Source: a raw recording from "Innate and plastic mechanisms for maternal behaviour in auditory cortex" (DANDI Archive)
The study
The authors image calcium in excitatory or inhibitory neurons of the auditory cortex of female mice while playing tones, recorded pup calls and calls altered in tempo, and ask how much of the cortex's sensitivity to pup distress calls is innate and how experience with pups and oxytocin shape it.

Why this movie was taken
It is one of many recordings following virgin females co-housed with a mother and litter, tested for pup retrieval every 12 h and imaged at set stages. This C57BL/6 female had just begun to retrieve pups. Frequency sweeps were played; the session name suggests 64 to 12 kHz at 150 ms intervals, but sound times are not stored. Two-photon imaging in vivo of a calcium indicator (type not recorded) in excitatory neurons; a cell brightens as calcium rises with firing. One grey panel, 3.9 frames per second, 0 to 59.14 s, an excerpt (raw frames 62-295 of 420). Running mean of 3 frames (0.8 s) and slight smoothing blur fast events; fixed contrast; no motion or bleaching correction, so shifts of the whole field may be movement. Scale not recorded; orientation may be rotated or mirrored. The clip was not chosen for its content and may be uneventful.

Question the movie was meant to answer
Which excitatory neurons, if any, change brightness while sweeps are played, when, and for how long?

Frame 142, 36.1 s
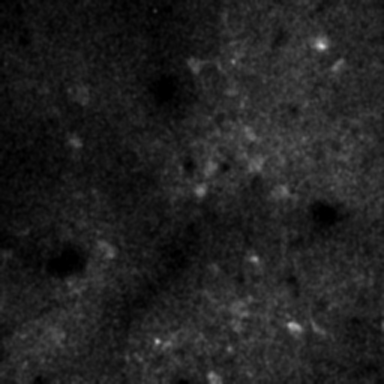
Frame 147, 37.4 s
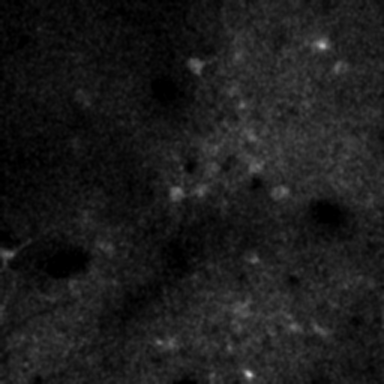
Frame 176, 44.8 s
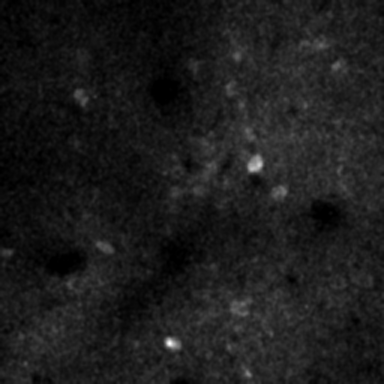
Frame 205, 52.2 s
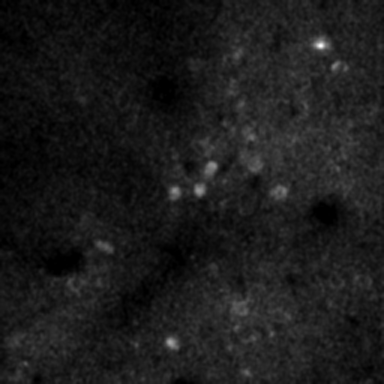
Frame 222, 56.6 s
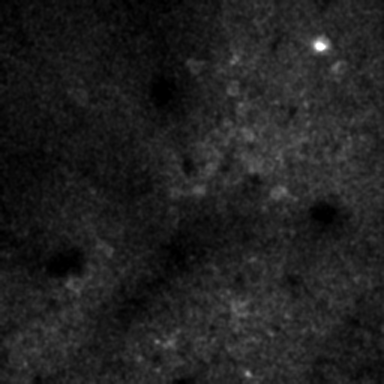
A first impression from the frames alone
At the fifth wave, bright cells are briefly swapped for neighbouring structures and then return, suggesting axial tissue displacement within the rhythm. Seen: the spindle-shaped cell and lower-field soma are bright at 45.6 s; at 47.1 s the spindle is replaced by a faint ring beside it and the soma is dimmer; by 48.9 s both are bright again. Similar neighbour swaps occur at 4.9-6.4 and 36.1 s. Inference: two distant cells dipping and recovering together look more like a reversible depth shift than simultaneous calcium loss followed by new firing. This challenges the co-activity reading in note 18 and the view that the wave set consists purely of sound responders. The displacement could itself be biological, such as a sound-evoked startle or movement.

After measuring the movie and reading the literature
Neighbouring cells take turns; no sign tissue moves
Two bright brain cells that seem briefly swapped for neighbours are more likely fading after their own calcium flashes while separate structures beside them brighten on a roughly 10-second beat; no clear depth movement was found, though a small one cannot be excluded.

What could not be tested comes first. There is no calcium-independent marker, no depth stack and no stored sound time, so a small depth shift cannot be excluded and the link to the sweeps is inferred.

The first reader saw two distant cells dim near 47 s, saw other structures beside them, and saw both return by 49 s, and suggested a brief shift in depth. The dimming and return are real for 2 of 2 cells, but not as one event. The soma brightens about 1 s before the spindle in the first flash; in the second the gap is about 0.35 s, within the 0.8 s averaging. Over the minute they hardly correlate (0.17).

Nor is one structure exchanged for another. The spindle fades while a second source at its lower right brightens, which makes a hook. That source is visible at 5 of 6 waves of field brightness, about 10.25 s apart, and is not distinct at the sixth. At two waves it lights up with the spindle already dark or faint, so it does not need the spindle to leave focus. The structure beside the soma rises at 6 of 6 waves. Both exceed 33 of 33 time-shifted controls, although the soma's neighbour also rises at an off-beat wave.

A large change of plane should alter passive tissue. In the swap frames fine texture is ordinary (0.729), whereas an earlier session of the same mouse scores 0.24 and a 30% blend 0.701. Some measurements go the other way. Texture dips to the 2.6th percentile within the wider swap window; passive bright spots dip slightly; and the soma decays faster here (half-decay 1.02 s) than in its four other events (1.54 to 2.56 s). Dark-spot contrast follows field brightness and cannot serve as a clean depth marker. A blend below about 20% would be missed.

A second rival is that the sound pauses ongoing cells, which would also fit the fast soma decay. Seven of 71 spots have their largest fall at the wave, above the simple expectation of two, but the same rule gives up to 26 of 71 at other phases, and onsets are not depleted. So a pause is not shown.

The best account is ordinary: structures that follow the beat touch cells that flash on their own schedule. This is claimed for these two pairs only. Weakly correlated close neighbours occur in 3 of 3 other movies, and intermingled, heterogeneous responses are established in mouse auditory cortex (PMC7331716). Nothing new is left. The practical lesson is to separate touching sources, or the spindle trace may carry a response that belongs to its neighbour. The source paper could not be opened.

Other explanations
1. Reversible depth shift, about 7%. For: overlapping dim frames, the fast soma decay, the texture minimum at the 2.6th percentile and a slight bright-spot dip; ratio contrast of bright spots 0.851+/-0.055 at f143-146, though absolute contrast there is 0.926+/-0.058; lateral shift about 0.6 px near 48 s. Against: the neighbour appears without a preceding spindle at 2 waves; staggered first onset; the large-plane control is far outside the observed range. A small shift is not excluded.
2. Sound-driven pause of ongoing cells, about 6%. For: spindle, soma and dot (136,344) have their lowest change at the wave (33/33 shifts); 7 of 71 spots do, against about 2 expected by simple rank. Against: with the identical rule other phases reach 26 of 71 (4-9 of 71 at phases 0 to +4 frames), so 7 is not exceptional; a narrower count gave 4 of 74, maximum 9; onsets are not depleted around the wave. The three spots include cells selected for dimming.
3. Neuropil subtraction or contrast: bright-spot ratio contrast falls to about 0.84 after waves, too small for 3- to 4-fold changes, and the unsubtracted crops show the sequence.
4. Both sources are parts of one cell (soma and process), about 2%: not testable in one plane, though their different timing argues against it.

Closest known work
Nearest opened: PMC7331716 (passages), awake mouse A1 two-photon: about 25-35% of neurons respond to tones and tuning is locally heterogeneous, so responding and non-responding cells lie together. Same kind of result; differs in using tones. Nothing new is left beyond one more example.
PMC11538960 (passages): ACx L2/3 responses to high-frequency sweeps, largely non-overlapping cells for sweeps, tones and calls; pups P12-P21.
PMC7318612 (passages): axial shifts of several micrometres change synapse intensities; corrected with a vessel marker. This is the proposed artefact; no such marker exists here.
PMC12685297 (passages): co-tuned and non-co-tuned auditory neurons are spatially intermingled; holographic stimulation.

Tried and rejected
Rigid registration, brightness trace. Single dark holes as depth markers: too noisy, pooled instead; the pooled dark-spot absolute contrast tracks field brightness (r=0.68) and is not a clean depth marker, which weakens my first use of it. Onset phase histogram. Suppressed-population counts. Exponential fits: spindle taus 0.68-1.66 s, soma 1.00, 4.02 and 5.09 s, so fits do not show one common indicator decay and were replaced by half-decay times. Other-session plane: a large, ungraded change, not a calibrated depth step.
Could processing have made it? The 3-frame mean blurs onsets by about a frame and can blend a decay with a rise, adding to the hook look; it cannot create a neighbour at waves with a dark spindle. One plane (the raw acquisition) cannot separate depth from calcium. The excerpt limits the count to six waves. Display gamma was inverted before measuring; fixed contrast clips cells brighter than these.

